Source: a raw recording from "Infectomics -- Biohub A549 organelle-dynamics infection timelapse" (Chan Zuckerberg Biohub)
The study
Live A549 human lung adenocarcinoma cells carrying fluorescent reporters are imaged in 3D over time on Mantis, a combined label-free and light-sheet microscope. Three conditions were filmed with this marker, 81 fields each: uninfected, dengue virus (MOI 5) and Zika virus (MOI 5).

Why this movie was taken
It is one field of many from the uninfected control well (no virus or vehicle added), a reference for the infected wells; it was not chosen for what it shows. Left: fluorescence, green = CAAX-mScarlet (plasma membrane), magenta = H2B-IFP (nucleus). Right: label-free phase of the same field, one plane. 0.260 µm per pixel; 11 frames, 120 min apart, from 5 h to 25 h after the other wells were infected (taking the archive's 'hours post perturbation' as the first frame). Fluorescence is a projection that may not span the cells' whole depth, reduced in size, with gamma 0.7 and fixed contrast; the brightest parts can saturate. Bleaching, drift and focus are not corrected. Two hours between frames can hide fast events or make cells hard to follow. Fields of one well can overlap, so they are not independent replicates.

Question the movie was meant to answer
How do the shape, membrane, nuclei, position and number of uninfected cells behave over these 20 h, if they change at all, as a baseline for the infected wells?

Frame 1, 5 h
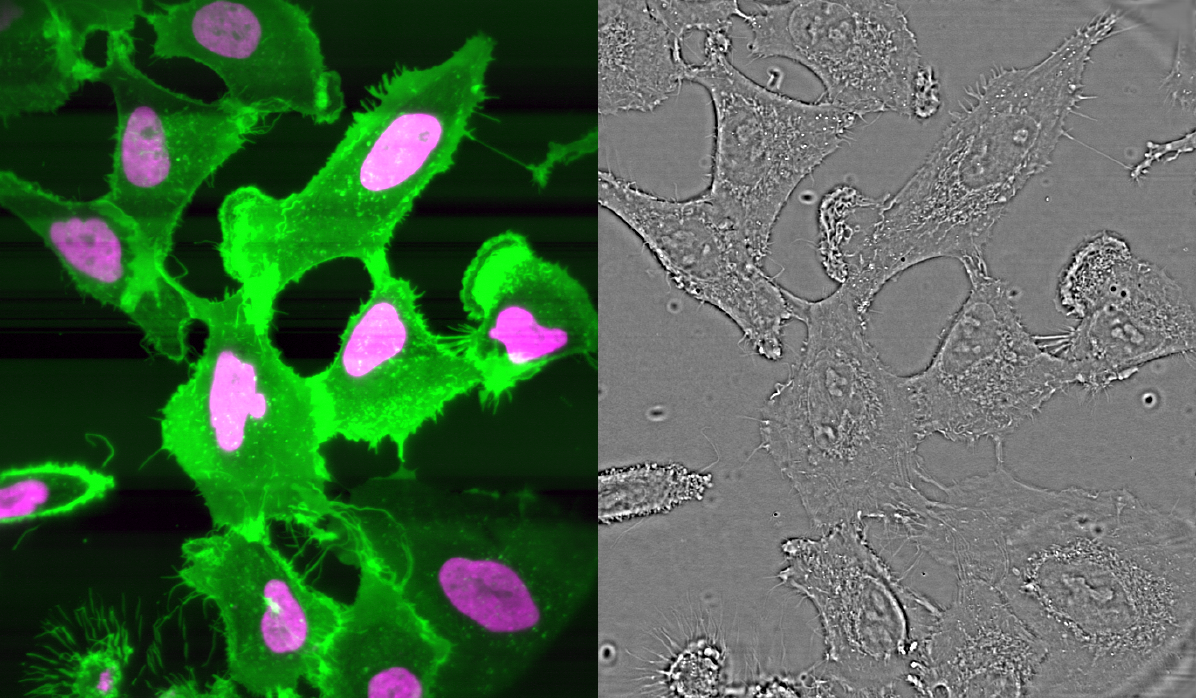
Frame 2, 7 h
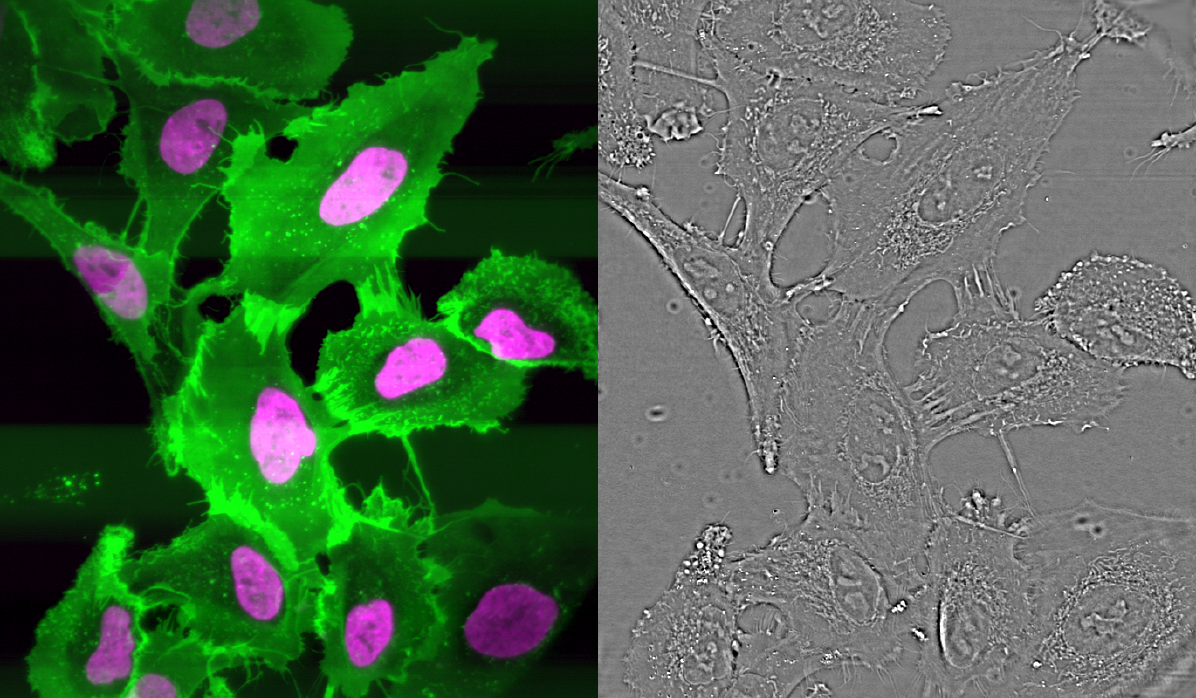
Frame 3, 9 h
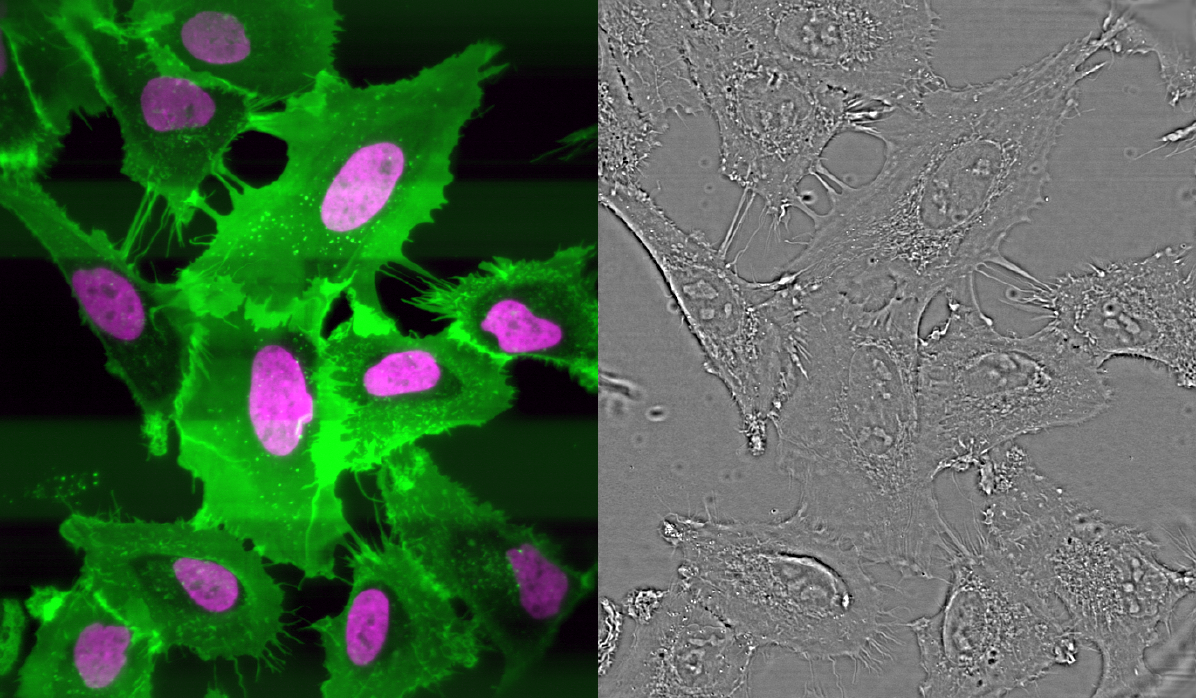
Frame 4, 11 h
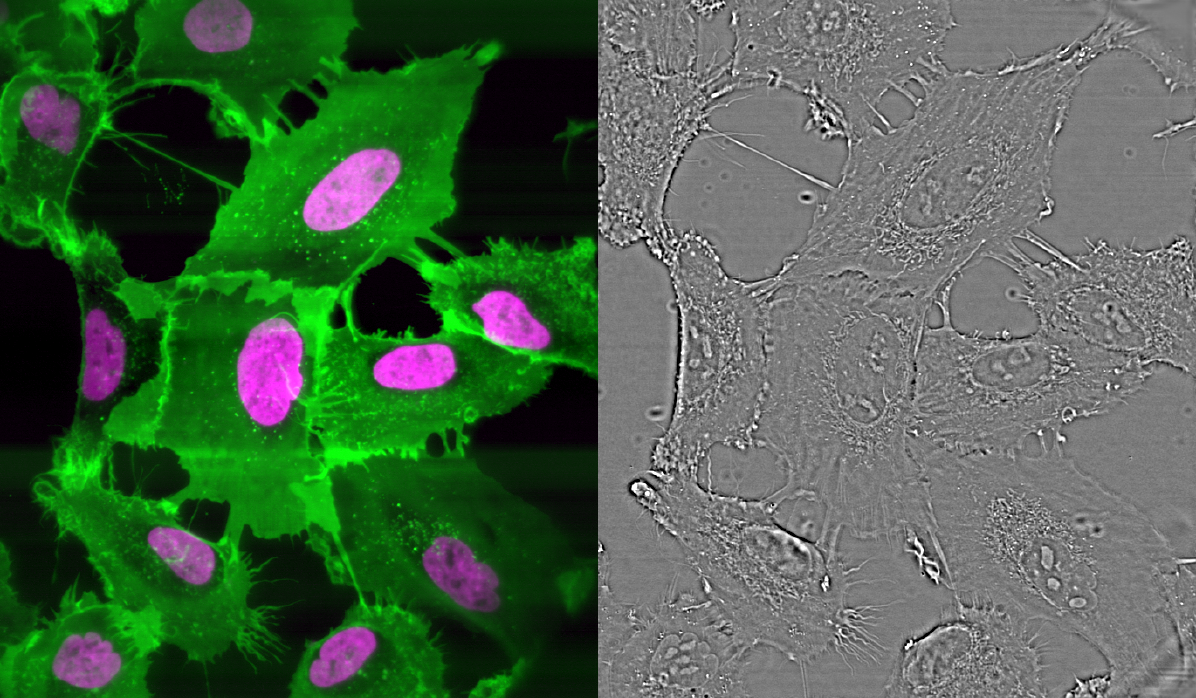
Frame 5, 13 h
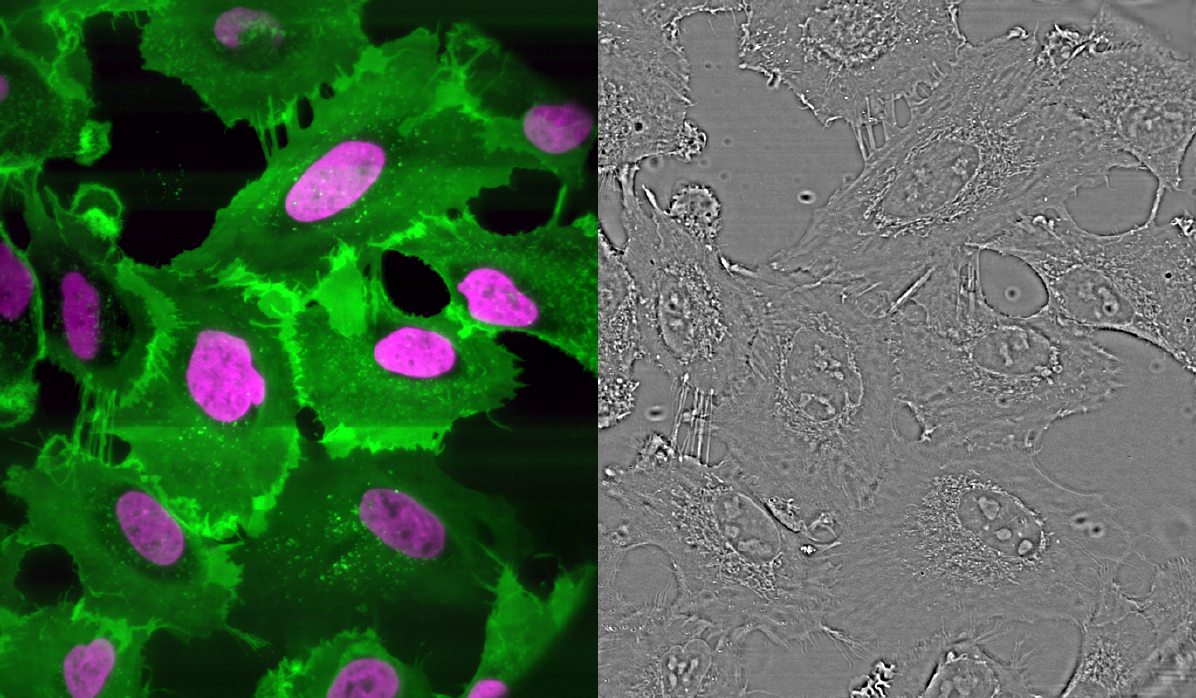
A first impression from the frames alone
One interphase nucleus repeatedly gains and loses lobes as its footprint changes. The nucleus is notched at 5 h, smoothest and widest (about 375 µm²) at 11 h, strongly multi-lobed at 15 h, clefted at 17 h, and notched near 270 µm² at 25 h. Most neighbours stay oval while also crawling and spreading. A fixed cancer-type nuclear shape does not fit, because lobes come and go within 2-4 h. Inference: a locally soft or excess lamina wrinkles when flattening tension falls, or perinuclear actin or microtubules indent it.

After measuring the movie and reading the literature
One nuclear lobe persists while others come and go
In one uninfected lung cancer cell the nucleus changed outline over 20 hours, but a notch at about the same place on it was detected in 8 or 9 of 11 frames, so the nucleus reshaped around a lasting fold more than it gained and lost lobes afresh; why it reshaped was not tested.

What could not be tested comes first: there is no z stack, lamina or cytoskeletal marker here, and cell spread area was not measured. The cause of the shape changes is therefore inference, and the finding concerns one nucleus.

That nucleus does change outline. Its H2B footprint went from 251 µm² and solidity 0.909 at 5 h to 361 µm² and 0.971 at 11 h, 318 µm² and 0.946 at 15 h, and 255 µm² and 0.959 at 25 h. Phase shows the 5 h lobe independently, so channel saturation did not make it. At 21 h, however, part of the nucleus is dim in the H2B projection, and at 15 h lobing is weaker in phase than in projection, so the projection contributes to part of the apparent change.

The first reader's central claim, that lobes come and go within hours, needs narrowing. A notch keeps nearly the same place relative to the nucleoli in 8 of 11 frames, or 9 depending on threshold, where random rotation gives about 5. A crease remains in phase at 9-13 h when the outline is nearly smooth. Extra notches of about 1 µm do appear at 15 h, and one lasts to 19 h.

The nucleus is not exceptional: about a quarter of 39 tracks are as irregular or vary more. All four other uninfected fields contain lobed nuclei. Fixed notch position also held in one neighbour and in three of five notched tracks of another field; it failed in one and was marginal in one.

Footprint and smoothness are associated across cleaned uninfected tracks (25 of 32 positive, median 0.38). Removing the time trend lowers the median to 0.27, with two of five fields near zero, and in this nucleus the link is not significant (0.54, p=0.09). An envelope with excess area remains the best reading at about 55%, but local pushing is not excluded: membrane filaments cross near the crease in 3 of 11 frames.

The behaviour is known in kind. Live MCF10A nuclei fold and unfold reversibly with spreading and crowding (PMC13650492), and blebbing nuclei carry long-lived primary and short-lived secondary protrusions (PMC13761373). The archive has no paper. What remains is a baseline caution: an uninfected A549 nucleus can look lobed or smooth within hours, in projection.

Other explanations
1. Tilt, rotation or limited projection depth with little true 3D change (about 15% as sole cause). For: H2B shadow at 21 h, weaker lobes in phase at 15 h. Against: phase shows the 5 h lobe; nucleoli keep their arrangement. Untested without z stacks.
2. Indentation by a thin process of the neighbour or a plasma-membrane fold (about 10%). For: CAAX filaments cross at or near the crease at 9, 11 and 17 h, 3 of 11 frames (by eye). Against: none seen at 13, 15, 23 or 25 h while the notch is there.
3. Indentation by the cell's own actin or microtubules, or a locally weak lamina (about 20%). Could explain a fixed position; no marker, cannot be tested; may coexist with the main reading.
4. Fixed shape: wrong for the whole outline, partly right for one lobe.
5. Crowding: distance to the three nearest nuclei does not track solidity (rho -0.11).

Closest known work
Nearest: PMC13650492 (opened at passages). Live MCF10A nuclei form wrinkles that are transient at low density, last longer at high density, and lessen as cells spread and nuclear area rises; attributed to excess envelope area. Same: untreated live epithelial cells, folds against projected area. Differs: lamin B1 marker, MCF10A/RPE1; I saw no tracking of fold position in the passages read.
PMC13761373 (opened at passages): primary nuclear blebs long-lived, secondary mostly reabsorbed within hours; HT1080 about 13 h. Same: one lasting and several passing protrusions. Differs: rupture-prone herniations in MEF/HT1080; this lobe is not dim in H2B.
PMC10308086 (opened at passages): excess lamina area model; theory.
PMC12910434 (opened at passages): HUVEC wrinkled and smooth nuclei at equal area and volume.
PMC9376816 (opened at passages): transient invaginations around microposts; bears on rival 2.
PMC13378562 (abstract only): wrinkled lamina in giant cancer cells.
Left as new: only that the case is A549 and that one notch keeps its place for up to 20 h.

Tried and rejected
Saturation as cause of the lobe: rejected, phase shows it. Threshold: notches hold at three. Pixelation: too small. Uniqueness: 26-28% of 39 tracks have lower mean or minimum solidity and 23-26% vary more, so it is not exceptional. Of five tracks passing a 'dynamic' cut, by eye one is a division, one a merged mask plus division, one a shading/shadow case; only two are lobed nuclei changing shape, one neighbour and one nucleus in field 003007, and the latter fails the fixed-position test (5 of 10, p=0.77). Neighbour distance: no relation. Not run: cell spread area (neighbours overlap), infected comparison (too few tracks).

